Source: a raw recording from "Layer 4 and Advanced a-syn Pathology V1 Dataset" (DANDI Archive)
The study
Alpha-synuclein preformed fibrils, which seed Lewy-like aggregates, were injected into mouse primary visual cortex (V1), and neuronal calcium was imaged there in vivo months later. The collection covers layer 4 (Scnn1a-Cre:GCaMP8s mice) and an advanced stage of pathology (Thy1-jRGECO1a mice).

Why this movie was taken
It is one of many runs following activity at the advanced stage. Live Thy1-jRGECO1a mouse 1258, 11 months after injection; the file does not say whether it received fibrils or was a control. The run is labelled DG, read as drifting gratings; stimulus times are not stored. Two-photon imaging of jRGECO1a, a red calcium indicator in excitatory neurons that brightens when they fire; it does not label aggregates. Left: fluorescence, fixed contrast. Right: same field, dF/F above each pixel's 30th percentile, black 0% to white +58%; fine speckle is noise, embossed edges are tissue motion. The clip is an excerpt (raw frames 803-1402 of 1500): 150 frames, 0.4 s apart, 0 to 59.6 s, each averaging 4 raw frames, smoothed in time and space, rigidly aligned; bleaching not corrected. Scale not recorded; the picture may be rotated or mirrored.

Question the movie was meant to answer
Does neuronal calcium change during this visual stimulation run, and if so where, when and in how much of the field?

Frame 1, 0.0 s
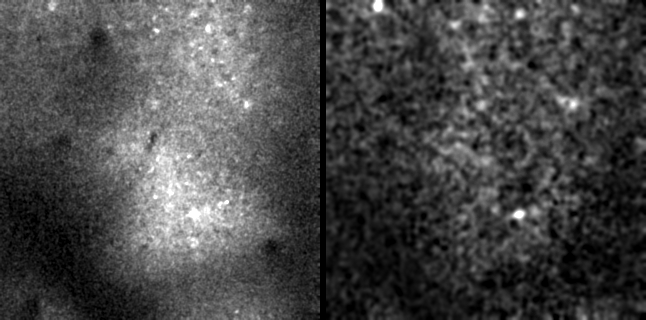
The tissue is mouse V1, where excitatory neurons carrying jRGECO1a sit in a dense neuropil of dendrites and axons. When such a neuron fires, calcium enters through voltage-gated channels, and it also enters dendrites at active synapses. The indicator binds it and brightens, then dims over hundreds of milliseconds as pumps and buffers clear the calcium. In healthy V1, drifting gratings drive neurons tuned to their orientation and direction. This run asks whether such activity is present at 11 months, when seeded alpha-synuclein, if this mouse received fibrils, could have damaged synapses and cells.

At the start the tissue is already raised rather than quiet: dF/F stands at about 11% in the middle of the field's range and covers most of it, so a broad neuropil input or an aroused brain state may already have been under way. One frame cannot show whether it is rising or falling. Fluorescence is brightest in a band through the middle of the field and fades to the sides, while the dark patches are probably blood vessels or their shadows. Few cell bodies can be outlined. The small bright puncta could be cut dendrites or boutons, but in Thy1-jRGECO1a mice the indicator also collects in lysosomes (PMC6181368), and lipofuscin accumulates with age, so brightness alone does not mean activity. A few compact spots rise clearly above this raised background, including one within the brightest cluster, a close pair on the flank of the upper tissue and two at the upper edge. These may be local calcium signals, and later frames must show whether they decay.

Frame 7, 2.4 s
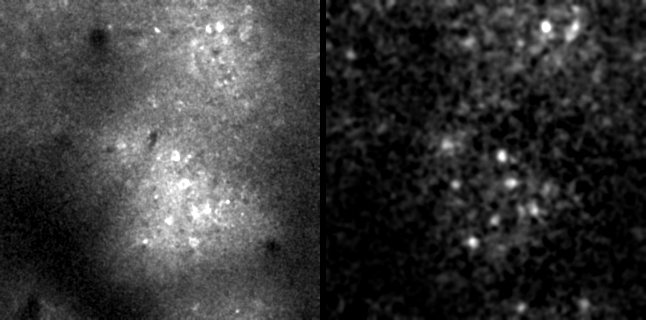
Several small groups of elements brighten in sequence, and the largest group rises almost together. One compact spot at the upper edge of the brightest cluster rises sharply by 0.8 s, stays high through 2.0 s and is only beginning to fade at 2.4 s. In V1 of Thy1-jRGECO1a mice the signal halves within about 0.1–0.2 s of the last response (PMC6181368), so a plateau this long suggests repeated firing rather than one short burst. The early pair on the upper-tissue flank fades by 2.0 s, as does the early spot within the cluster, while at least five spots around the cluster and several in the upper tissue rise together at 2.0–2.4 s, as a shared input or brain-state change would make them do.

The diffuse signal dips by 1.2 s, recovers a little to about 8% at 2.0 s and then drops to about 4% by 2.4 s. The group therefore rises around a small neuropil lift and outlasts it. Without stimulus times none of this can be tied to a grating.

A slow focus shift could also bring bright structures in and out of view: fine texture in the upper tissue changes too. Several bright puncta persist with little dF/F, fitting stored indicator or lipofuscin.

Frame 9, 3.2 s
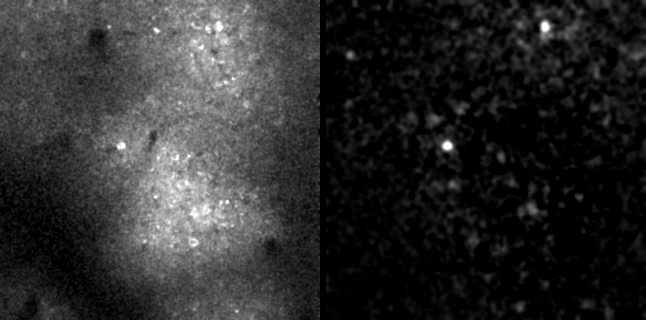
Activity narrows to two strong sources as a group of spots in and around the brightest cluster fades together. Most are already weaker at 2.8 s and nearly gone by 3.2 s, a pace that fits calcium clearance and indicator unbinding after a brief burst. At least five fade almost in step, as they rose, so some of these elements probably shared an input or a brain-state fluctuation. Diffuse dF/F falls with them, from about 4% to under 1%.

One element beside the small dark slit, probably a vessel, does the opposite, growing from a faint haze to the strongest spot near the cluster, about 70% above its baseline. The upper spot stays bright throughout while its neighbour fades, so it may be receiving repeated firing.

A focus shift remains a rival here: the diffuse signal drops as the spots fade, and the rising element sharpens as it brightens. A ring low in the cluster, probably a soma whose nucleus excludes indicator, shows little dF/F, so it is visible but not evidently active.

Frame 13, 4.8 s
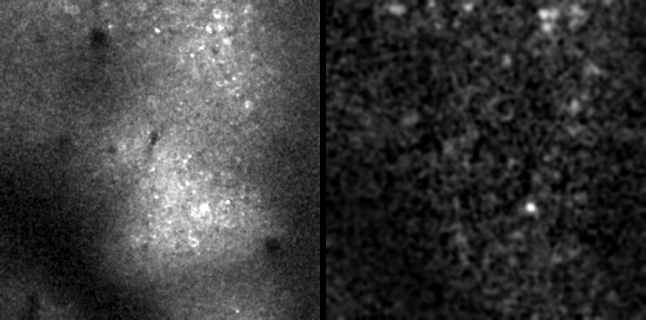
The two strongest sources decline and an element inside the brightest cluster takes over. The element beside the slit-shaped vessel stays high to 3.6 s, is weaker at 4.0 s and sinks back into haze by 4.4 s, giving it a full rise and fall as expected of a calcium transient. The upper source falls by about 4.0 s but then holds at roughly half its peak, so it is not fully silent. The cluster element, where a faint remnant of the earlier group lingered at 3.2 s, is dim at 4.4 s and strong by 4.8 s, probably because the same cell or process fired again.

From 4.4 s the diffuse signal also lifts across nearly the whole field, reaching about 6–7% dF/F at 4.8 s, the first clear widespread rise from a low level. Neuropil could be sharing a visual or arousal-related input, but tissue movement could do the same: ring-shaped outlines, probably somata, emerge at the upper edge as neighbouring texture changes, so the new spots there are doubtful as firing. The cluster source far exceeds the local diffuse rise, making it the better candidate for real activity.

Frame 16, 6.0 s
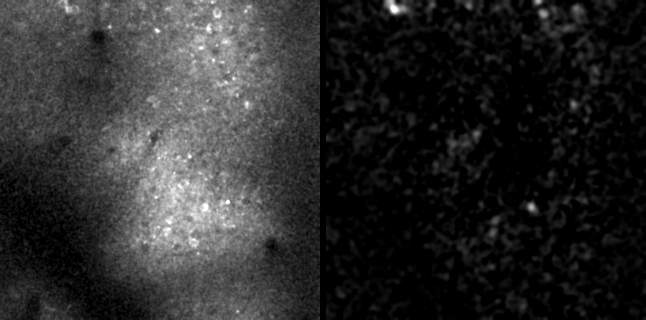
The shared rise proves short-lived, while a few local sources outlast it. Diffuse dF/F is still raised at 5.2 s, eases by 5.6 s and falls over most of the field by 6.0 s, leaving the middle darkest. A lift lasting under two seconds is compatible with a brief neuropil input ending, and although fine texture in the cluster changes a little, the ring low in the cluster and the vessel stay in place. The cluster element stays strong through 5.6 s and then weakens; firing probably sustained it before calcium clearance took over.

At the upper edge, beyond the round dark patch and well away from the ring-shaped somata, a curved profile climbs from 4.8 s, is brightest at about 5.2–5.6 s and remains the strongest source at 6.0 s. It brightens in fluorescence as well, so a burst in a cell or process there is possible, but it lies on the border, where alignment is least secure. Among the ringed somata, one stays in place and brightens more modestly to about 5.2 s, so my doubt about firing there now applies less to it. A hazy patch beside the slit-shaped vessel also rises by 5.6 s and partly outlasts the general fall, suggesting locally shared neuropil activity.

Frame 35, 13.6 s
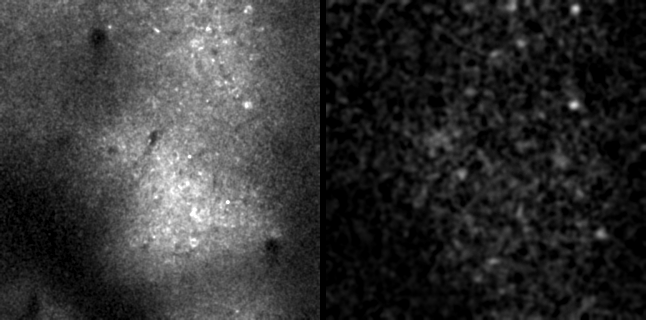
The local sources fall silent together, then some of the same ones return. By 6.8–7.2 s dF/F is almost gone across the field, and stable puncta lose roughly a tenth of their contrast, so a small focus change may add to a real lull in firing. Diffuse signal partly recovers to about 3% at 8.4–8.8 s without strong local sources.

From 10.8 s the element that dominated the cluster near 5 s brightens again with at least two neighbours, strongest at 11.2–11.6 s, while diffuse dF/F stays low; all three are gone or nearly so by 12.4 s. Repeated bursts in a small co-active group would explain this. The same depth returning to focus could too, though the upper-edge source does not come back with them, arguing against a simple refocus.

By 13.6 s activity has moved: the element on the upper-tissue flank that was bright at the start, and weak at 5–6 and 11.2 s, is now strong, and the haze beside the slit-shaped vessel returns amid a broad diffuse rise that built from 12.4 s. Different subsets seem to take turns. The diffuse lifts near 4.8, 8.8 and 13 s are spaced about four to five seconds apart, so a regular drive such as a repeated stimulus is possible, but three lifts are too few to decide.

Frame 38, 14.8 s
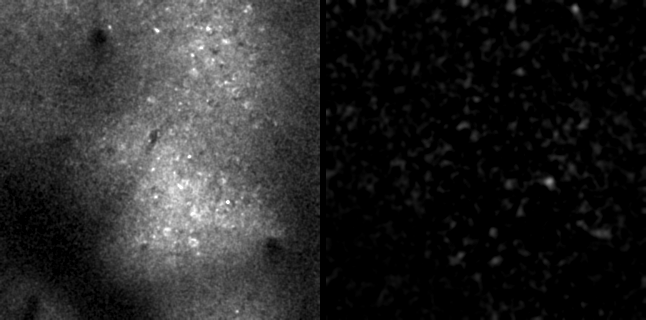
The broad rise collapses and leaves one new source rising against it. Diffuse dF/F, still high at 14.0 s, drops sharply at 14.4 s and is almost gone by 14.8 s, taking the haze beside the slit-shaped vessel with it. The upper-tissue element weakens at 14.0 s and is lost at 14.4 s, while the upper-edge source holds through 14.0 s before fading. Two elements low in the cluster stay raised until 14.4 s, then fade. These staggered endings fit separate bursts whose calcium is then cleared.

Small dark spots, perhaps nuclei or vessel cross-sections, stand out in the upper tissue from 14.4 s. The bright puncta and the ring low in the cluster keep their sharpness and place over the same step, so fading haze, rather than a change of depth, probably exposes them. A ring in dF/F beside the vessel at 14.4 s is too brief and faint to call a firing soma.

An element on the cluster's flank appears at 14.4 s and strengthens by 14.8 s despite the general fall. With the surrounding structures steady it is more likely to be firing than coming into focus; its decay will help decide.

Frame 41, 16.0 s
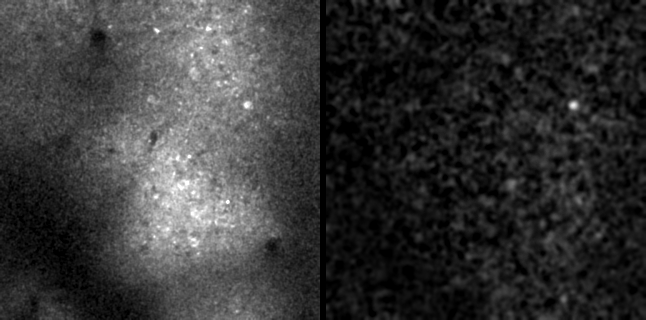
The element on the flank of the upper tissue, well away from the brightest cluster, fires again and gives the clearest local signal since 14.8 s. It is the same site that was strong at 13.6 s and lost at 14.4 s; it begins to rise at 15.6 s and is strong in both fluorescence and dF/F by 16.0 s, about 50% above its baseline. A focus change would have to favour this one structure twice, so repeated bursts that load a soma or thick dendrite with calcium are the more likely cause; the new decay is still to be seen.

The cluster-flank element holds through 15.2 s, weakens at 15.6 s and is lost by 16.0 s. That completes a brief rise and fall and makes firing the better reading. An upper-tissue spot and a pair near the round dark vessel also brighten at 15.2 s and fade by 16.0 s, so activity remains sparse and staggered.

Diffuse dF/F climbs from 15.2 s, probably as renewed neuropil input, since fine structures stay in focus.

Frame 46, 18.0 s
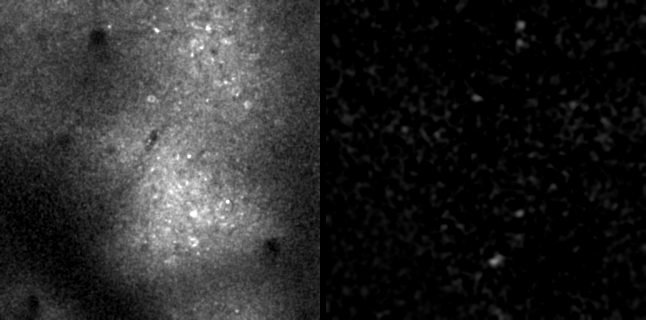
A broad lift crests at 16.8 s, and activity then passes from the flank element to a small, scattered set of sources. Diffuse dF/F reaches about 6% at 16.8 s, holds to 17.2 s, drops from 17.6 s and almost vanishes by 18.0 s, as a brief shared neuropil input would make it do. The flank element stays strong to 16.4 s, is a little weaker but still raised through 17.6 s and is nearly lost by 18.0 s, completing the decay I was waiting for. Its roughly two-second span is much longer than the indicator's own decay, so firing probably continued until calcium clearance won.

One cluster element is faint at 16.8 s, strong at 17.2–17.6 s and dim by 18.0 s. A distant upper-tissue element rises at 17.2 s and also fades, so the two may share an input, perhaps the one behind the lift, though one coincidence is weak evidence. At 17.6 s, signals strengthen at the cluster's lower border, beside the upper element and at a ring-shaped profile, probably a soma; the border source best outlasts the others.

The staggered rises and decays, with stable structures still in view, favour sparse firing over refocusing.

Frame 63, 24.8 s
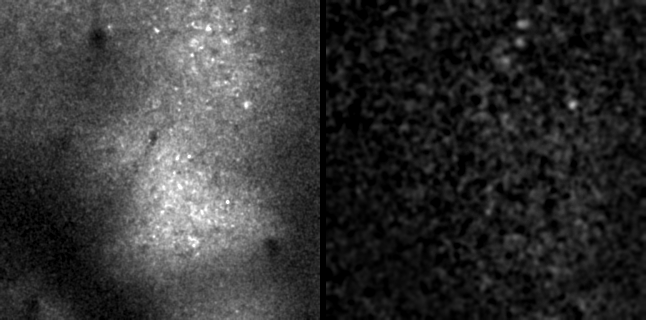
The network falls nearly silent from 18.0 to 19.6 s, then elements that fired earlier become active again with a new broad lift. Diffuse dF/F peaks at 20.8 s, and by 20.8–21.2 s two earlier sites fire together: the upper-tissue element seen at 17.2 s, which fades by 22.0 s, and the flank element that peaked near 16 s. The flank element is strongest at 21.2–21.6 s, weakens at 22.4 s and is faint by 23.6–24.0 s. Second bursts in the same cells or processes, followed by calcium clearance, are the likeliest reason. The flank element brightens again by 24.8 s, more modestly.

Three elements low in the cluster rise together at 22.4 s and are nearly gone by 23.6 s, probably through shared input. One at the upper edge then dominates at 23.6 s but is lost by 24.8 s, when the upper-tissue pair active at 18.0 s returns.

Diffuse dF/F subsides after 20.8 s and lifts again over most of the field by 24.8 s. The crests near 13, 16.8, 20.8 and 24.8 s now come about four seconds apart, which slow brain-state drift would hardly produce, so repeated visual input is a good candidate. Local sites join some lifts and not others, so neuropil input and local firing seem loosely coupled.

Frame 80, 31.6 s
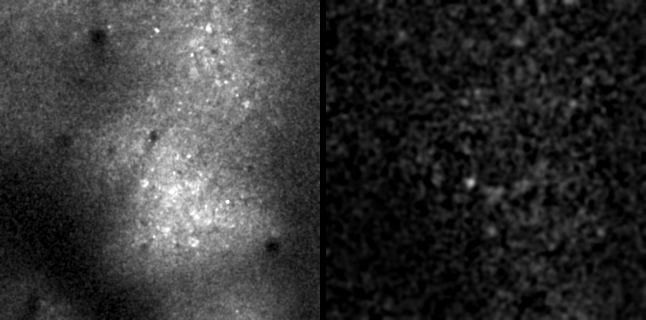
Activity moves between single sites, and one of them can now be identified as a probable soma. A ring-shaped cell at the upper edge, its dark centre probably an indicator-free nucleus, is visible at 27.2 s with little dF/F. It then brightens strongly by 28.0 s, stays high at 29.2 s after the diffuse signal has dropped, and is lost by 30.4 s. Because the ring was outlined before it brightened, a burst of firing is more likely than mere arrival in focus, though the cell sits near the border.

Other sources are briefer. One beyond the slit-shaped vessel rises at 25.6 s, is brightest at 26.0 s and fades by 26.8 s, against an almost silent field. By 31.6 s an element on the cluster's opposite margin from the flank site dominates, with a hazier patch next to it that could be active neuropil.

Diffuse dF/F crests at 24.8 and 28.4 s and starts up again at 31.6 s, falling almost to baseline in between. This continues the roughly four-second spacing of the earlier lifts, so a repeated visual input remains the simplest explanation, although without stimulus times it is not proven.

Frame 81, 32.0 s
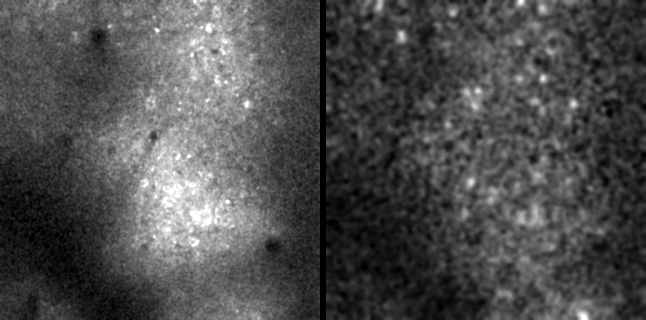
The network makes its broadest rise since the clip began, and neuropil and probable somata brighten together within 0.4 s. Diffuse dF/F, about 4% at 31.6 s when the next regular lift was due, jumps to about 13% and climbs through most of the field, least in the darkest, probably vessel-shaded tissue, while scattered compact sources appear in the upper tissue and at both borders. The onset fits the four-second cycle, but the size does not: it is already at least twice the ordinary crests since 4.8 s, so an arousal-related or other brain-state input may be adding to a visual one. The element on the cluster's margin, already active at 31.6 s, persists and strengthens little, so it probably began firing before this wave.

Low in the cluster, a probable soma brightens around a darker centre. Above the slit-shaped vessel, three close dF/F spots appear; one falls on a small ring in the fluorescence, probably a single soma, and the other two lie beyond it, so they are probably neighbouring cells or processes. Both rings also become clearer in fluorescence, as expected of cytosolic calcium, but a depth shift could do the same across the field; their decay will help.

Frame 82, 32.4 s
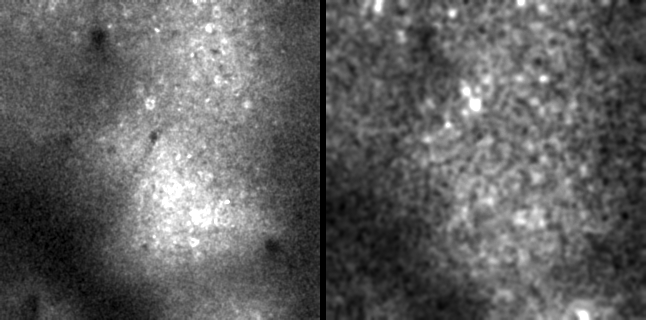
A probable soma above the slit-shaped vessel now fires most strongly. Its ring, already outlined at 32.0 s, brightens markedly in fluorescence, and its dF/F roughly doubles, from about 40% to about 90%, while the surroundings rise far less. A burst loading the cytosol with calcium explains this better than refocusing, since puncta elsewhere in the upper tissue soften over the same step. The strongest dF/F spot sits on this ring; the smaller spots around it lie outside and probably belong to neighbouring cells or processes that are active at the same time.

Diffuse dF/F climbs further to about 20%, its highest in the clip so far, notably around the cluster and toward the lower border, and nearly the whole field takes part, so the shared wave is still building, probably as neuropil input, with motion possible. Not every source follows it: the cluster-margin element declines, ending the episode seen since 31.6 s, and the flank element and an upper-tissue spot also weaken. The probable soma low in the cluster stays raised. Local firing is therefore only partly tied to the wave.

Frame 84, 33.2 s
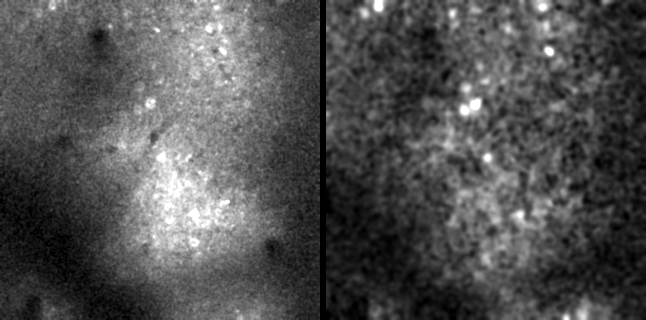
The shared wave begins to ebb while several local sources outlast it or start up. Diffuse dF/F holds near 19% at 32.8 s, then eases to about 14% by 33.2 s, least within the cluster, so neuropil input has probably weakened and calcium is being cleared, though the field is still far above its usual level. The probable soma above the slit-shaped vessel crests at 32.8 s, at about twice its baseline fluorescence, and stays strong, suggesting continued firing. Its close neighbour on one side strengthens from 32.8 s, while another farther up weakens; these opposite courses support separate cells or processes.

Two compact elements become strong at 33.2 s, one at the cluster's upper edge, only faint at 32.8 s, and one in the upper tissue. Both also brighten in fluorescence, as new bursts would make them do. However, some rings in the upper tissue fade and dark spots emerge there, so a depth shift is a serious rival until they decay. Low in the cluster, one compact part of the raised patch persists as its surroundings dim.

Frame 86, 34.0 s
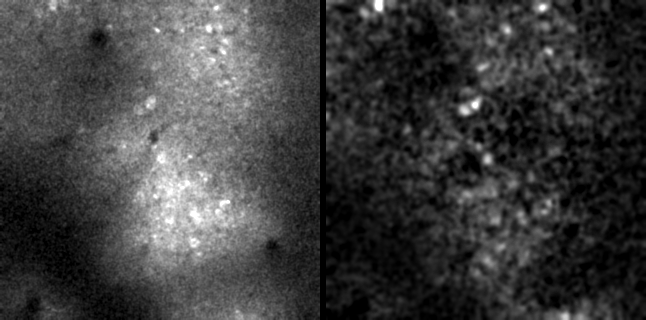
The wave halves, and some of the cells and processes that outlasted it begin to dim as well. Diffuse dF/F falls from about 14% to 7% by 34.0 s, still as high as the ordinary crests earlier in the clip, so neuropil input is weakening but the tissue has not yet returned to rest. The upper-tissue element and the one at the cluster's upper edge are strong at 33.6 s; by 34.0 s the first has weakened clearly and the second has started down. Those decays make short bursts followed by calcium clearance more likely. The compact part low in the cluster fades sooner, mostly by 33.6 s.

Above the slit-shaped vessel, the probable soma dims from about 95% to 65% but remains among the strongest local sources. Its neighbour, weaker by 34.0 s, coincides with a second faint ring, so these are probably two adjacent somata that were active together. One upper-edge source stays near the top of the scale, suggesting longer firing, although it touches the border.

A modest dF/F ring appears on the cluster's flank at 34.0 s, but upper-tissue texture changes too, so a depth shift could have produced it.

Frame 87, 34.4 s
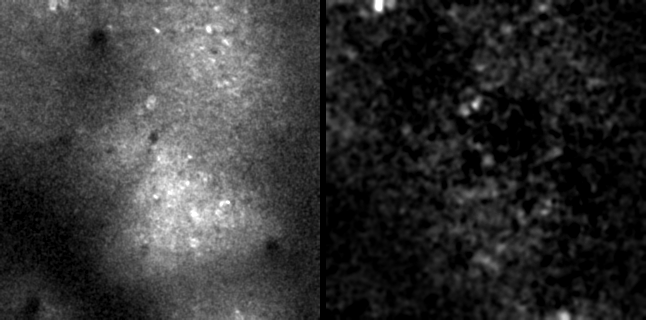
The network settles further toward quiet, as calcium from the last bursts is probably cleared without much new firing. The two adjacent probable somata above the slit-shaped vessel dim together, yet their paired dF/F spots stay distinct. The cell with the clearer ring is still the brighter and remains outlined in fluorescence. Its signal has now declined over several frames since 32.4–32.8 s, a course that fits an ending burst better than a sudden loss of focus. The element at the cluster's upper edge fades to a weak remnant, and most upper-tissue spots nearly vanish.

The ring on the cluster's flank loses most of its dF/F while the bright profile there stays sharp, so its rise was brief and weak evidence of firing. The upper-edge source remains near the top of the scale, with a smaller one at the lower border; sustained firing or border motion could explain either. New small dark spots around the cluster suggest that a depth shift contributes to the general dimming.

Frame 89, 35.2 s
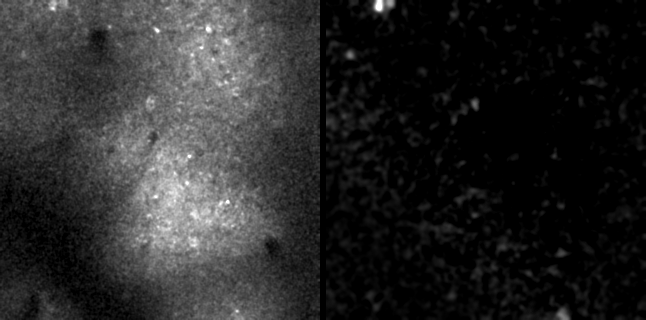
The network sinks into one of its quietest moments, as it did near 7 and 19 s. Diffuse dF/F fades at 34.8 s and is almost absent by 35.2 s, most completely in the brighter middle tissue. Calcium clearance after the shared wave probably accounts for part of this.

The two adjacent probable somata above the slit-shaped vessel continue their gradual decline: the clearer ring keeps a weak dF/F remnant and a faint outline, while its neighbour is nearly lost. This staged decay of a cell still in view remains the best evidence here for a real transient.

Depth probably shifts as well. The ringed profile on the cluster's flank breaks into two sharp puncta, and other small puncta stand out more as the haze around them dims. The upper-edge source alone stays strong, so prolonged firing or a border displacement is possible. A small spot in the tissue to one side persists weakly, too faint to call a burst.

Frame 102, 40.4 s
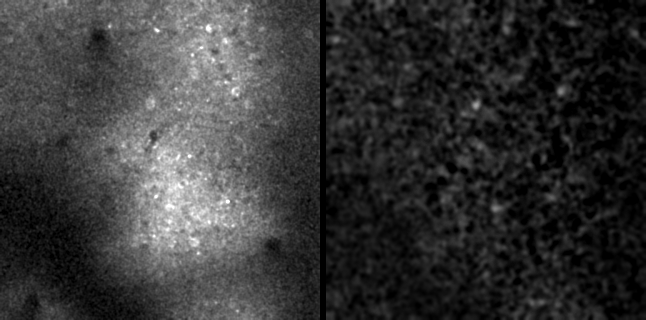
Two probable somata fire close together after a quiet spell. The upper-edge source is nearly gone by 36.0 s, and diffuse dF/F makes a modest lift that crests at 36.4 s, four seconds after the great wave. Only weak local signals accompany or follow it, including a brief return beside the slit-shaped vessel at 36.0 s, one cluster element at 36.4–36.8 s and an upper-tissue element at 37.6 s. After near silence at 37–38 s, the soma above the vessel that fired at 32.4 s is clearly raised again by 38.8 s, as is a ringed cell at the lower end of the upper tissue. Both are strong at 39.2–39.6 s and weak by 40.4 s, yet their rings remain outlined, so calcium clearance after short bursts explains the fall better than loss of focus. A ring low in the cluster is also clear but shows little dF/F, so being in view is not enough to produce these signals.

Diffuse dF/F rises from 39.2 s and is still climbing, to about 5%, at 40.4 s as the somata dim, again four seconds after the previous crest. The two cells therefore fire ahead of the shared neuropil lift, not because of its peak, although the same input could drive both at different speeds.

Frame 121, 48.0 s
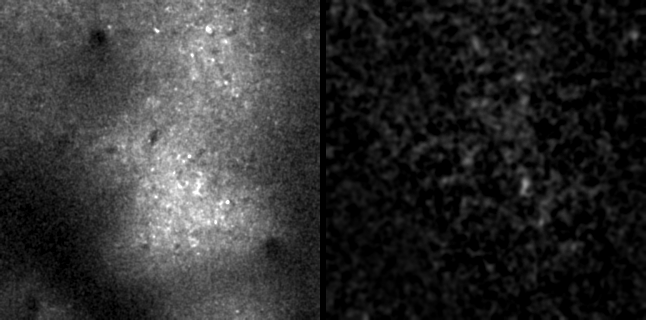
Probable somata fire in alternation, a broad lift recruits a new set, and an intense single-site burst follows in the cluster. The soma above the slit-shaped vessel strengthens again at 41.2–41.6 s while the ringed cell in the lower part of the upper tissue is quiet. By 42.4 s that cell dominates instead, so the two, active together at 39.6 s, probably do not depend on one common input.

Local signals nearly vanish at 43.6–44.0 s. Diffuse dF/F then lifts to about 6% at 44.4–44.8 s, four seconds after the last crest, and with it a compact profile low in the cluster fires strongly, together with an upper-tissue element, suggesting shared input. Another ringed cell in the upper tissue is active at 45.6 s; its dF/F declines by 46.8 s with the ring still outlined, as calcium clearance would produce.

Below the slit-shaped vessel, the cluster-margin element that fired at 31.6 s climbs from modest at 45.6 s to a filled, intensely bright profile at 46.0–46.8 s, almost 70% above baseline, and is gone by 48.0 s. So large a rise, with diffuse dF/F low, suggests a strong spike burst that did not need a neuropil surge. A second element deeper in the cluster peaks at about 47.2 s and is weakening at 48.0 s.

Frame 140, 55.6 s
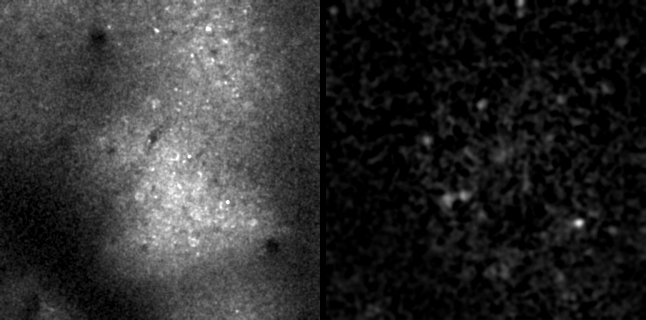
Two sites in the cluster fire together, fall quiet, then become active again to different degrees, each time with a small diffuse lift. Diffuse dF/F crests at about 4% at 48.8 s and again at 52.8 s, keeping the four-second spacing. Around the first crest the compact profile low in the cluster, also active at 44.8 s, reaches the top of the dF/F scale by 48.8–49.2 s, and a ringed cell just below the slit-shaped vessel, probably a soma, at the site that was bright in the first two seconds, brightens at 49.2 s. Both are weak by 50.4 s but still visible in fluorescence, so calcium clearance after a burst explains the fall better than loss of focus. After near silence at 52.0 s, the ringed cell is intense again at 53.2–54.0 s while the lower profile is only modest. They may share an input, but its effect or their own excitability differs between bursts. An upper-tissue element also brightens with both crests, as it did at 44.4 s, so it follows the rhythm more regularly.

As the ringed cell dims at 54.4 s, two small spots appear beside the vessel and are gone by 55.6 s. A flank pair and a strong source near the round dark vessel at the cluster's lower side are then active, against little diffuse signal.

